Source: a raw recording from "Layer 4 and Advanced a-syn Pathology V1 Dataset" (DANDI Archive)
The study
Alpha-synuclein preformed fibrils, which seed Lewy-like aggregates, were injected into mouse primary visual cortex (V1). Neuronal calcium was then imaged in vivo, in layer 4 at 3-6 months after injection and in a separate mouse line at an advanced stage.

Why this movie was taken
It is one of many routine recordings collected to follow V1 activity, not picked for what it shows. It shows live Scnn1a-Cre:GCaMP8s mouse 1273 at 4 months; the file does not say whether it got fibrils or was a control. The run is labelled DG, read as drifting gratings; stimulus times are not stored. Two-photon GCaMP8s, targeted mainly to layer 4 excitatory neurons, brightens when they fire and does not label aggregates. Left: fluorescence at fixed contrast. Right: same field, dF/F above each pixel's 30th percentile in this clip, black 0% to white +52%; fine speckle is noise, embossed edges are tissue motion. The 59.6 s clip (150 frames, 0.4 s apart) covers raw frames 648-1247 of 1500, recorded at 10 Hz. Averaging four raw frames blurs fast events. Frames were resized, rigidly aligned and smoothed, and dim pixels damped on the right. Scale unknown; the view may be rotated or mirrored.

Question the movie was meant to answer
Which cells, if any, change in calcium signal during the visual stimulation run, when, and are any changes shared between cells?

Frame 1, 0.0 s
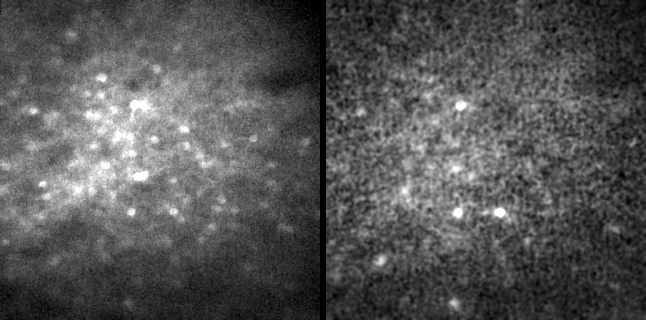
These are mainly layer 4 excitatory neurons in the visual cortex of a living mouse, seen as compact cell bodies amid a haze of neuropil (dendrites, axons and out-of-focus cells). In V1 generally, layer 4 is the main target of visual thalamic input, and its cells also excite one another and are restrained by local inhibition. When a neuron spikes, voltage-gated channels admit calcium, which binds GCaMP8s and brightens it; the signal then fades as calcium is cleared and the sensor releases it. Drifting gratings should recruit cells according to their orientation and direction preferences, so the run asks who responds and whether neighbours respond together. Fibril-seeded aggregates could alter that activity, but they are unlabelled here and this mouse's treatment is unknown.

The clip opens mid-run with a few strong cells inside a field-wide high. The neuropil is raised everywhere, more than a tenth above its usual brightness, as shared input would do. Three well-separated somata stand far above even this level, one in the bright central cluster and two below it, so they have probably fired within the last second or so. A few others, including two near the lower edge, are modestly raised. The bright paired somata between the strong responders rise little beyond the haze, so their brightness probably reflects high expression or steady calcium rather than a strong new transient. One frame cannot establish stimulus locking or synchrony.

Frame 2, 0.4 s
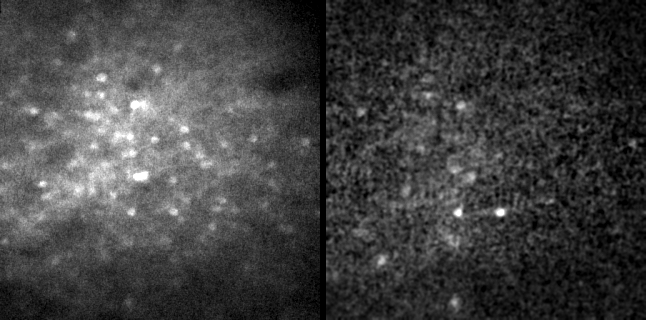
Two of the three strongly active neurons hold their response while the haze around them falls. The two lower somata stay at or near the top of the dF/F scale, so they either keep firing or started from a higher peak; because the scale clips at +52%, a partial decay could be hidden. The soma in the central cluster falls from the top of the scale to about 34%, but its surroundings lose nearly as much in the same 0.4 s. It still stands clearly above them, so its firing may have slowed without having stopped.

The haze drops across nearly the whole field, cell-poor areas included. Neuropil pools many dendrites and axons, and in mouse V1 it is known to vary coherently across at least 200 micrometres (PMC5519560), so this may mark the end of a shared wave of input; a brightness change could look similar. No new strong transient appears.

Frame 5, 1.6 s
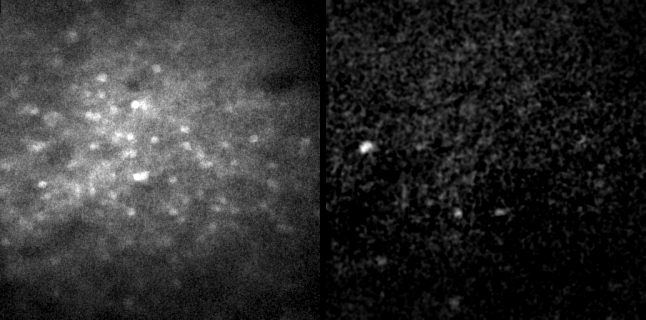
Activity passes from one set of layer 4 neurons to another. A neuron on the flank of the central cluster, quiet at 0.4 s, begins to brighten by 0.8 s, reaches the top of the dF/F scale by 1.2 s and is still near it at 1.6 s. It also brightens in raw fluorescence. It has probably fired a burst or several spikes over this second, since calcium from a single spike should already be fading.

The lower pair meanwhile decays out of step: one drops by 0.8 s, while its partner holds until about 1.2 s and then falls, so firing probably ended at different times. A weaker soma farther down also fades. A new grating favouring the flank cell could explain the handover, but so could spontaneous firing.

The neuropil keeps sinking over about a second, most deeply below and to one side of the cluster. Waning shared input or slow focus drift could do this; neither alone explains one cell's rise.

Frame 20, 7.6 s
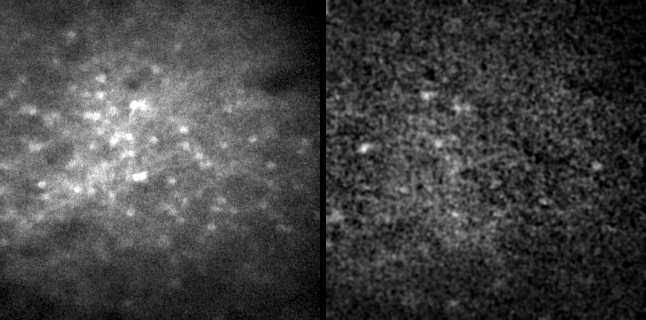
The flank neuron is the steadiest responder so far: it stays near the top of the dF/F scale from 1.6 to 5.6 s, then weakens but still stands clearly above the haze at 7.6 s. Calcium from one brief burst should have faded sooner, so this cell probably kept firing for several seconds, perhaps during a preferred grating.

Two lower neurons that were active as the clip opened respond again. The soma nearest the lower edge rises at 2.8-3.2 s, and the right-hand member of the strong lower pair climbs back to about 40% at 4.4 s before fading by 5.6 s. These are second responses rather than slow tails, so both have probably fired again.

The surrounding neuropil rises at 4.8 s, collapses below baseline by 6.4 s and rebounds at 7.6 s, which argues against one-way focus drift and fits fluctuating network input. At 7.6 s several somata in the central cluster and one distant cell brighten with it, the first hint of shared activation here. However, a thin process also appears and a dark edge flanks one soma, so tissue motion may account for part of this.

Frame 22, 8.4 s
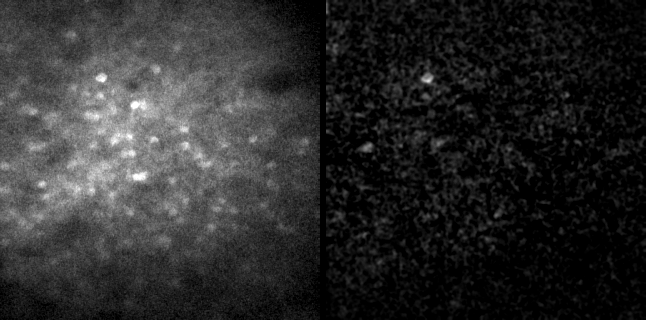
A layer 4 neuron at the upper edge of the cluster begins a response of its own as activity around it subsides. It sits near baseline at 8.0 s, then brightens by 8.4 s in both raw fluorescence and dF/F, so it probably fired a short burst within that 0.4 s. Because its neighbours and the haze are dimming, a field-wide brightness change cannot explain its rise.

The shared rise at 7.6 s proves brief: the cluster somata and the distant cell that stood out then have largely faded by 8.0 s, along with the thin process. The neuropil dims at 8.0 s and sinks further by 8.4 s. A short pulse of common input would do this, but so would a small movement into and out of the focal plane, so the case for synchrony stays weak.

The long-active flank neuron, still among the brightest cells at 7.6 s, outlasts this drop and is modestly raised at 8.4 s. Its signal is the tail of a response that began near 1 s, not part of the brief shared rise.

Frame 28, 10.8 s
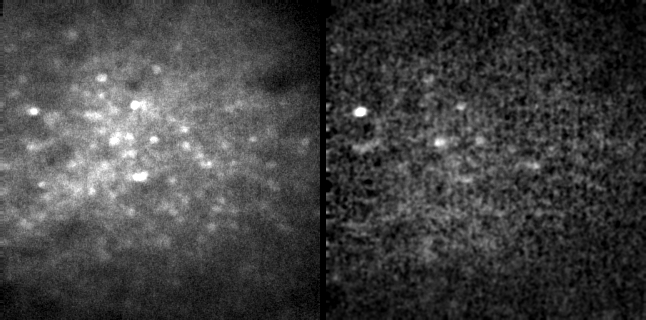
Activity passes from the upper-edge neuron to one on the cluster's outer side. The upper-edge cell peaks at about 8.8 s, stays high at 9.2 s and drops sharply by 9.6 s, as expected if a burst of about a second ends and calcium is cleared. The outlying cell is only faintly raised at 9.2 s, then nears the top of the dF/F scale by 9.6 s and stays there through 10.8 s. Its raw fluorescence climbs too, so it has probably fired repeatedly. A change of grating could cause this swap, but without stimulus times it remains a guess.

A central soma instead climbs slowly and unevenly from 8.4 s to its strongest at 10.8 s, suggesting a gradually rising firing rate. The neuropil recovers from its low at 8.8 s, and by 10.8 s a few other cluster somata are modestly raised. Shared input could explain this, but streaks and a shifted edge at 10.8 s indicate tissue movement, so these small late rises are weak evidence of synchrony.

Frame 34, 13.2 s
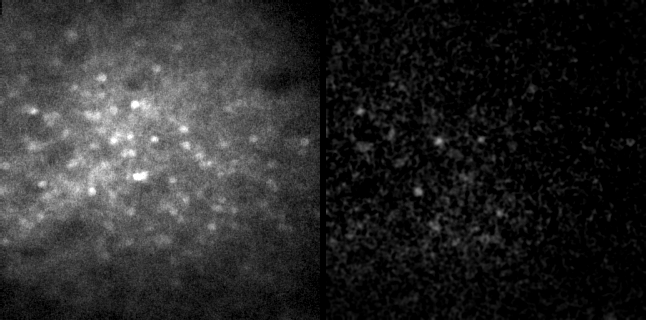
The layer 4 neurons keep handing activity on with staggered, overlapping responses rather than firing as a group. The outlying neuron holds near the top of the dF/F scale until 11.6 s, then declines stepwise to a faint signal by 13.2 s. A decay this gradual suggests firing that tapered off, or slow calcium clearance after a large load. As it fades, a soma in the central cluster brightens by 11.6 s, holds through 12.4 s and then wanes, while a lower soma emerges faintly at 12.4 s and is clear by 12.8 s. The slowly climbing central soma has stopped rising and stays modestly active throughout.

The neuropil swells at 11.2-11.6 s, drops at 12.0 s, rebounds at 12.8 s and sinks again by 13.2 s. Both newly active somata stand out through its low phases, which supports their own spiking. The latest drop reaches even cell-poor tissue, so focus or brightness changes may add to waning network input and exaggerate the final fading of the somata.

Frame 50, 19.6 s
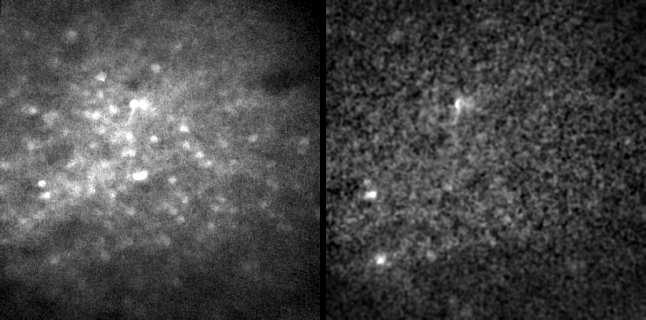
After a lull, a new group of layer 4 neurons takes over, and two close neighbours are active together. The lower soma from 13.2 s has faded by 14.4 s. The outlying neuron brightens again at 15.2 s alongside weak cluster signals and raised neuropil, but little stands out by 16.4 s. This quiet could be a gap between gratings or a non-preferred stimulus.

At 18.4 s two adjacent somata on the cluster's outer flank are clearly active, the upper already faintly raised at 17.6 s. By 19.6 s the upper has largely faded while its neighbour stays strong, so they may share input or tuning but do not stop firing together. Another soma farther down, faint at 18.4 s, is now bright.

The bright soma at the cluster's top also gains signal along one edge and in an attached process, perhaps a dendrite carrying calcium. Because the haze rises even in cell-poor tissue, a focus shift may have brought that process into view.

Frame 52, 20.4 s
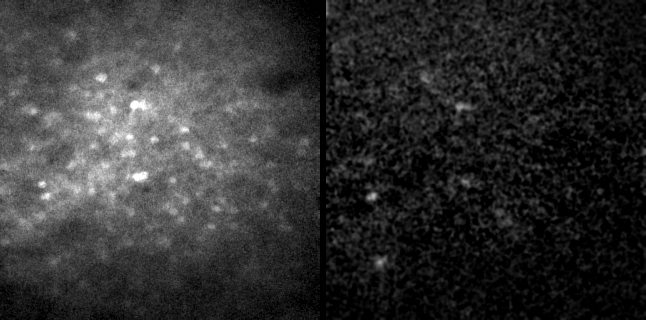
The two neurons that were strong at 19.6 s, the lower of the flank neighbours and the soma farther down, are now winding down, still out of step. The flank cell holds near its peak at 20.0 s while the other already weakens, and by 20.4 s both are only modestly raised. They still stand clear of the haze, so their remaining signal is probably their own calcium, being cleared as firing slows or stops. The upper flank neighbour is back at baseline.

The neuropil, which was high at 19.6 s, returns to about its usual level by 20.4 s, so the fading somata are not lost in a blackout; part of their drop is the end of this shared rise. The process below the bright top soma shortens at 20.0 s and vanishes at 20.4 s, in step with that soma's own weakening. That fits calcium falling in a dendrite of the same cell, although a small focus change could do the same. The faint new signals at the upper-edge soma and bright pair are too weak, and too close to shifted edges, to count as responses.

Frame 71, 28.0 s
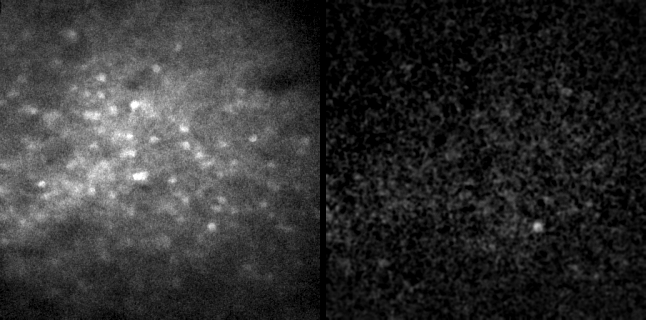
Layer 4 activity passes to a new set of neurons, giving the clearest hint so far of shared activation. A distant soma beyond the cluster and, on the opposite side, the upper of the flank neighbours rise together at 22.8 s. By 23.2 s they are joined by a soma between the distant cell and the bright pair and by one side of the pair. The distant soma nears the top of the dF/F scale at 24.0 s while the upper flank cell is already waning. The haze is lower than at 22.8 s, so a field-wide brightening cannot explain the other three, although displacement could mimic the pair's signal. All largely fade by 25.6 s, so common input or similar tuning is possible, but one overlap proves neither.

A lower soma, faint at 25.6 s, jumps to the top of the scale at 26.0 s, with the distant soma briefly raised again beside it. It stays strong through 27.6 s and has partly decayed by 28.0 s, fitting several spikes followed by calcium clearance.

The haze low at 21.6 s is modest, about a tenth below average, and leaves both earlier responders faintly visible. Its reach into cell-poor tissue does not exclude network input, because neuropil is spread through that tissue too.

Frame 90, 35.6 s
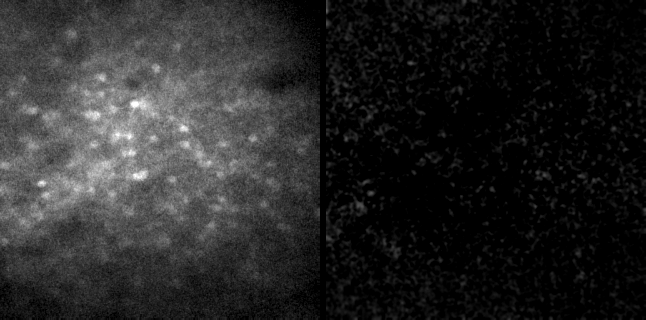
Layer 4 activity thins out here, ending in a lull with no strongly active neuron. The lower soma that dominated at 28.0 s fades over about four seconds, remaining modestly raised at 29.2 and 30.4 s and only faint by 32.0 s, as tapering firing or slow calcium clearance would give.

Other responses are small and brief. A soma on the far flank, below the two flank neighbours, rises at 28.4-28.8 s and then weakens, together with a faint soma on the cluster's upper side at 28.8 s. At 32.0 s two well-separated somata, one just above the fading cell and one farther up on the same side of the cluster, stand out within a field-wide rise in haze and are gone by 32.8-33.2 s. They could share input or tuning.

The neuropil now looks rhythmic: it sinks near 29.6 and 33.6 s, rebounds fully at 34.8-35.2 s, and sinks again at 35.6-36.0 s. A cycle near 4 s also appears in other runs of this mouse and in other mice, as expected if gratings arrive at a fixed interval, although stimulus times are missing. A few somata on the far flank brighten within the 34.8 s rebound. The crescent beside a cluster soma at 33.2 s probably reflects displacement, not firing.

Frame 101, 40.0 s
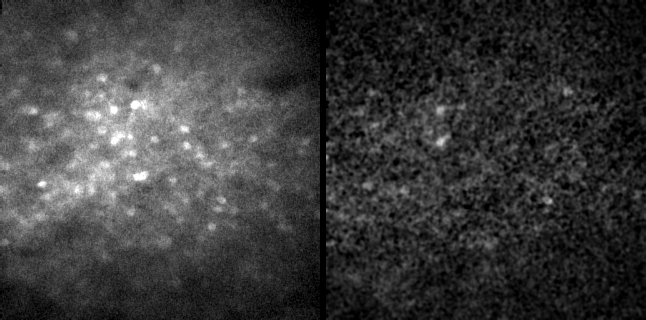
The lull gives way to weak, local activity in the central cluster rather than a broad recruitment of layer 4. The neuropil recovers first, brightening by 36.8 s and across the field by 37.6 s while hardly any central soma stands out, so that rise may reflect shared subthreshold or distant input.

By 38.4 s the central soma that had climbed slowly at 8.4-10.8 s is raised again, with a weaker soma beside the bright top cell. At 39.2 s the haze falls to one of its lows, yet the central soma stays clearly visible, so a field-wide brightening cannot explain it and it has probably fired. Both stand out at 40.0 s, and the soma beside the top cell is clearly brighter in raw fluorescence than during the lull. Similar timing in these two cells hints at common input without establishing it.

Two distant somata also appear at 40.0 s, and they are the same two that rose together at 32.0 s. A repeated pairing 8 s apart is better evidence of shared drive or tuning than one overlap, but both times the haze was high too, and some somata look streaked at 40.0 s, suggesting movement.

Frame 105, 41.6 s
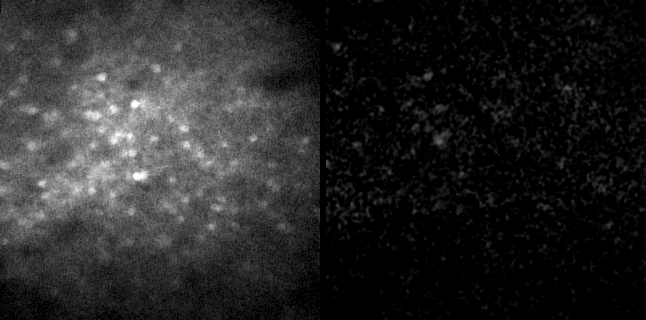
A layer 4 neuron at the upper edge of the cluster now fires a brief burst, while the two cluster cells active at 40.0 s part ways. The upper-edge neuron sits at baseline at 40.0 s, is bright by 40.4 s and stays so at 40.8 s in both dF/F and raw fluorescence, even as the haze falls. It is already weaker at 41.2 s although the haze has partly recovered, so this decline probably reflects calcium clearance after firing slowed or stopped. The soma beside the bright top cell fades by 40.4 s, whereas the central soma persists as a compact signal, weakening through 41.6 s. Its persistence supports real spiking rather than displacement alone.

A distant neuron beyond the upper flank rises by 40.4-40.8 s, overlapping the upper-edge cell. Shared input or tuning is possible, but one overlap is thin evidence. By 41.6 s the haze has slipped only about 5% below its average, so it exaggerates the final fading of these somata only slightly.

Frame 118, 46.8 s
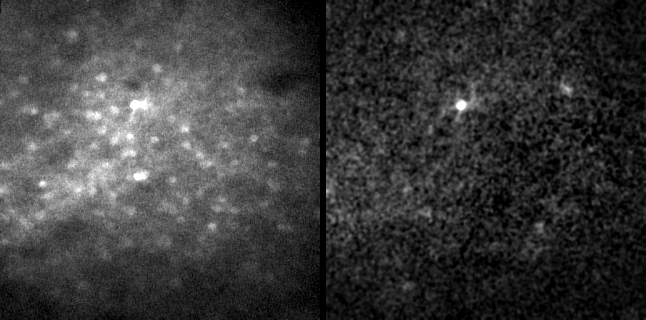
The bright neuron at the top of the cluster produces the strongest response since 28.0 s. It is modestly raised at 44.0 s, near baseline at 45.6 and 46.0 s, rises at 46.4 s and tops the dF/F scale at 46.8 s, so it has probably fired a burst within 0.8 s. Fine processes radiate from it at 46.8 s, as if calcium also rose in its dendrites. The process below it matches the one seen at 19.6 s, which strengthens the case that this is one of its own branches, although the simultaneous rise in haze means a focus shift could still help reveal it.

Before this, the upper-edge and central cells lingered weakly, fading after about 43.2 and 44.0 s respectively. The lower soma that fired strongly at 26 s responds again, more weakly, from 44.4 s, and it persists through the haze low at 46.0 s, which supports its own spiking. It remains modestly raised now. The distant soma on that side, already seen at 32.0 and 40.0 s, joins at 46.4-46.8 s, but the field-wide brightening makes the overlap weak evidence of shared input.

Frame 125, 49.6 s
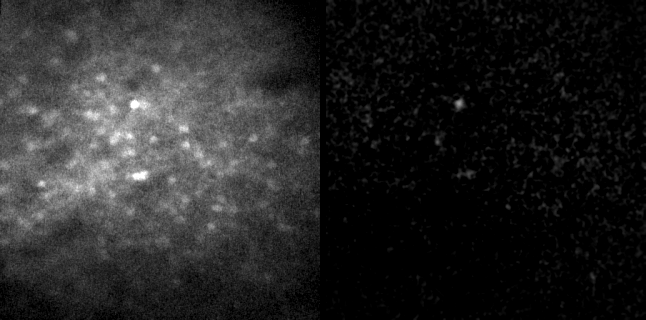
The bright neuron at the top of the cluster sustains its response for over a second, then winds down. It holds at the top of the dF/F scale through 48.4 s, eases at 48.8 s and is only modestly raised at 49.6 s, so it probably kept firing before calcium clearance took over. The process below it persists to 48.0 s and is gone by 48.4 s, while the soma is still at the top of the scale. Faster clearance in a thin dendrite would do this, but the haze falls at the same moment, so focus remains a rival.

The distant soma beyond the upper flank peaks at 47.2 s, is still high at 48.0 s and fades over the next second. On the opposite side, one soma brightens at 47.2 s and a close neighbour is strongest at 47.6 s; both are gone by 49.2 s. These overlaps hint at shared drive, but within a bright haze.

One side of the bright pair emerges at 48.8-49.2 s despite the falling haze, so spiking is plausible. Its smeared outline at 49.6 s, however, suggests movement. The darkening starts in the lower tissue and spreads upward. Such an uneven decline is not what a uniform brightness change would give, and fading regional input or tilt fits it better.

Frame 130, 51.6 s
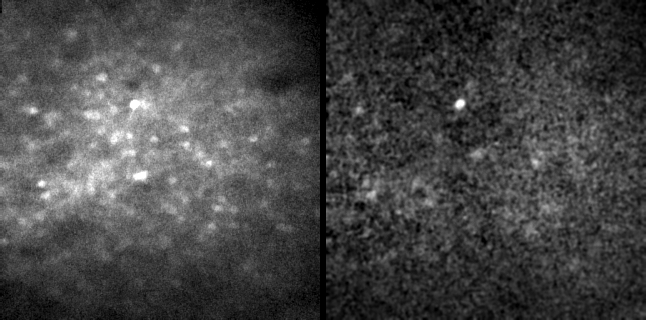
The bright neuron at the top of the cluster fires again before its previous response has fully cleared. Its signal stays modest at 49.6-50.0 s, strengthens through 50.8 s while the surround is still nearly dark, and reaches the top of the dF/F scale by 51.2 s. That start in low haze supports renewed spiking, so the winding down at 49.6 s was only a pause. No branches appear around it this time, even as the haze rises, so the processes seen at 46.8 s may have needed a larger calcium load or a different focus.

A central soma below it is modestly active from 50.0 to 51.2 s, then fades as the haze brightens, pointing to firing that stops independently. A soma on the far flank emerges at 50.8 s and persists, also gaining raw fluorescence, so it has probably fired. The overlap hints at shared drive, but the cells part ways. Weaker rises on the opposite side at 51.2-51.6 s accompany field-wide brightening and are less certain.

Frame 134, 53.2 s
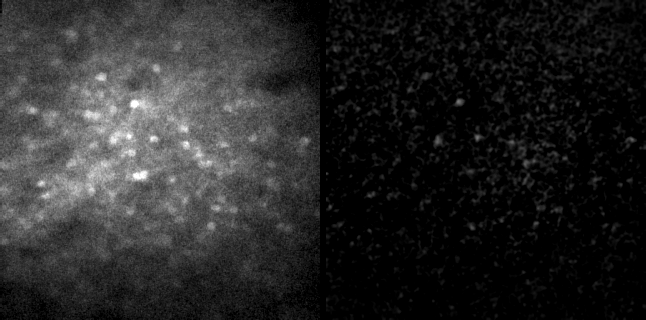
The bright neuron at the top of the cluster ends its second burst. Its signal falls from the top of the dF/F scale to a modest level by 52.0 s while the haze brightens, so general dimming cannot explain the drop; firing has probably slowed or stopped. A modest signal then lingers through 53.2 s, fitting slow calcium clearance or low-rate firing.

The other responders do not follow it. The lower of the two flank neighbours, last strong at 20.0 s, stays bright at 52.0 s and has nearly vanished by 52.4 s. A neuron at the opposite edge of the field emerges at 52.0 s and still stands out at 52.4 s as the haze falls, gaining raw fluorescence too, so it has probably fired briefly. This staggering argues against one synchronous event.

By 53.2 s the neuropil has slipped a few percent below its average, four seconds after its previous decline, which fits the recurring field-wide cycle better than an isolated focus change. Two central somata remain faintly visible, one already hinted at 52.8 s, but they are too weak to call responses.

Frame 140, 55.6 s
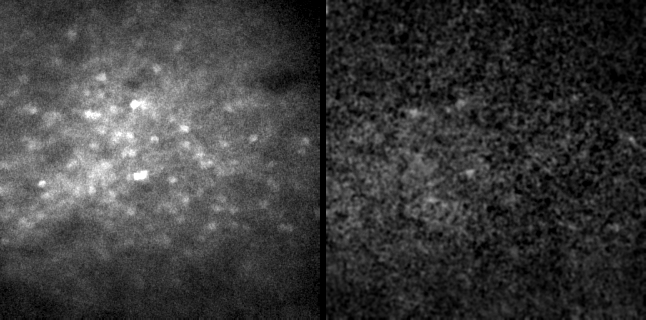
The layer 4 network passes through another lull, broken mainly by a small, brief response in the bright neuron at the top of the cluster. Its leftover signal shrinks to a trace at 53.6-54.0 s and is lost by 54.4 s, although the haze is already recovering. It returns faintly at 54.8 s and is clear at 55.2 s against a still-dark local surround, so it has probably fired again, about 4 s after its last burst and more weakly. By 55.6 s it fades while the haze rises, fitting calcium clearance, though its changed outline suggests some displacement.

The haze reaches a low at 53.6 s, about a tenth below average, returns unevenly, strongest in the lower tissue at 54.4 s, and covers the field by 55.6 s. A uniform brightness change would not return region by region, so shared but spatially uneven input is the likelier cause. A flank soma is weakly raised at 54.8-55.2 s, then lost in the haze. At 55.6 s a soma beside the cluster's top and one side of the bright pair emerge, too weakly to establish synchrony.

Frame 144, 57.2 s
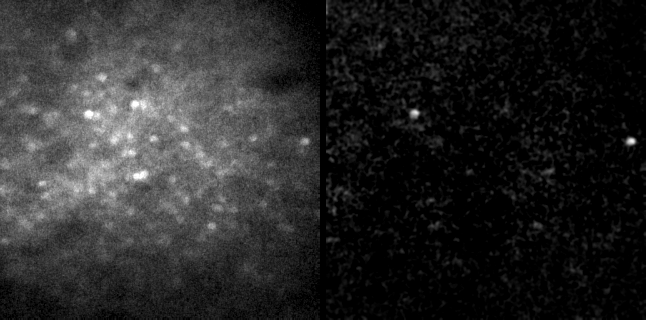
Two widely separated layer 4 neurons become active together while the rest of the network quietens, one of the better-supported overlaps so far. The far-edge neuron, which also responded at 52.0-52.4 s, leads: it is barely raised at 55.6 s, distinct by 56.0 s and near the top of the dF/F scale by 56.8 s. The soma beside the cluster's top, only a faint smear at 55.6 s, strengthens from 56.8 s and is compact and bright at 57.2 s. Both gain raw fluorescence and persist as the haze falls, so both have probably fired repeatedly. This soma was also weakly raised at 52.0 s, so the overlap may be a repeat; shared drive or similar tuning is possible, but the staggered starts prove neither.

One side of the bright pair strengthens briefly at 56.0 s and fades by 56.8 s, before the haze falls, fitting a small, short response. At 57.2 s the haze is only a few percent below average, so neither neuron's signal depends on a field-wide change.

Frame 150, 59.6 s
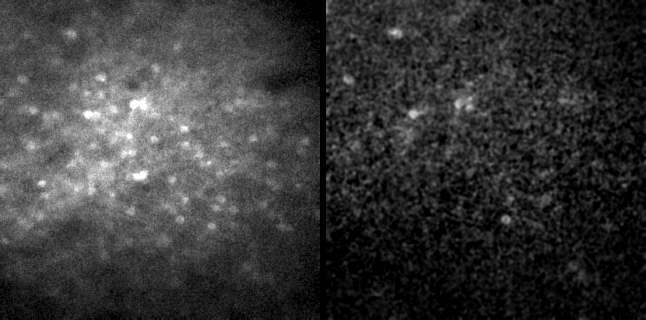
The two neurons that overlapped at 57.2 s wind down together, then only one recovers. Both the far-edge neuron and the soma beside the cluster's top drop sharply by 57.6 s and are faint by 58.0 s, which fits calcium clearance after firing stops, though the falling haze contributes a little. The far-edge cell is lost by 59.6 s despite the returning haze, while the cluster soma strengthens at 59.2 s and stays raised, so it may have fired again.

At 59.6 s several separated somata appear at once: two on the upper flank, the bright top neuron with signal beside it, and one below the cluster. This resembles shared activation, but the haze rises field-wide and some somata look smeared, so focus or movement could contribute.

Over the clip, individual layer 4 cells are sparse and mostly staggered, with several repeat responders, while the neuropil rises and falls together on a cycle of about 4 s. That cycle is the best sign of timing by the gratings, since other runs and other mice share it, but without stimulus times it is an inference, and true synchrony between cells is not established.

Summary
Layer 4 excitatory neurons in V1 generally combine thalamic input with local excitation and inhibition. Spiking admits calcium, which brightens GCaMP8s until the calcium is cleared. Here somatic activity was sparse and passed between small, changing sets of cells. The bright neuron at the cluster's top and two lower somata were active at 0.0 s. A flank neuron then stayed high from about 0.8 to 5.6 s, an upper-edge cell peaked near 8.8 s, and an outlying cell was strong from 9.6 to 11.6 s. Other small groups followed at 18.4-20.0 and 22.8-24.4 s, and a lower soma at 26.0-27.6 s. After a lull around 33-36 s, a central soma and then the upper-edge cell (40.4-40.8 s) responded again. The bright top neuron had strong responses at 46.8-48.8 and 51.2-51.6 s and a weaker one at 55.2 s. Two widely separated cells overlapped near 57 s, and several weak signals ended the clip. The neuropil rose and fell across the field on a cycle of about 4 s, with lows usually 5-14% below average. In V1 generally, neuropil responds reliably to gratings and varies coherently over at least 200 micrometres (PMC5519560), so shared visual input is a likely cause.

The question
Partly answered. Individual cells clearly changed: the best evidence is the top neuron (0.0, 46.8-48.8, 51.2 s), the outlying cell (9.6-11.6 s), the flank neuron (0.8-5.6 s), the upper-edge cell (8.4-9.2, 40.4-40.8 s), the lower soma (26.0-27.6 s) and the far-edge neuron (56.0-57.2 s). Several of these rises occurred while the haze was steady or falling. Some changes overlapped, notably at 18.4-19.6, 22.8-24.4 and 56.8-57.2 s, but onsets or decays usually differed. Two distant somata rose together twice, at 32.0 and 40.0 s, both times in a bright haze. The most widely shared change is the 4 s neuropil cycle. It also appears in five other runs covering this mouse and three others, so it probably follows the grating schedule, but stimulus times are needed to prove this. Without treatment information the movie says nothing about fibril effects.

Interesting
1. The neuropil cycle has a period of 4.0 s, holds its phase through the clip and explains about a quarter of the haze's variance; the other runs give 3.9-4.0 s. The haze often returns unevenly across the field and the image stays equally sharp at its lows, which argues against uniform brightness change or defocus as the sole cause. Confidence in the cycle is high, in stimulus timing moderate. Align the full 10 Hz trace to stimulus logs, and compare with blank-screen runs and a calcium-independent reference fluorophore.

2. The top neuron brightened near 46.8, 51.2 and 55.2 s, with a modest signal at 59.6 s, roughly every 4 s and mostly weaker, near the neuropil rises. Repeated effective stimulation with adaptation could explain this, as could spontaneous bursting, and this neuron was mostly quiet during many earlier cycles. Confidence is high in the two strong responses, low in locking. Test tuning with many repeats per direction.

3. Processes appeared around the top neuron at 46.8 s and below it at 19.6-20.0 s and until 48.0 s, but not during its 51.2 s response. Dendritic calcium may need larger bursts or coincident input; focus is an equal rival. Confidence is low. Test with sparse labelling and fast volumetric imaging.

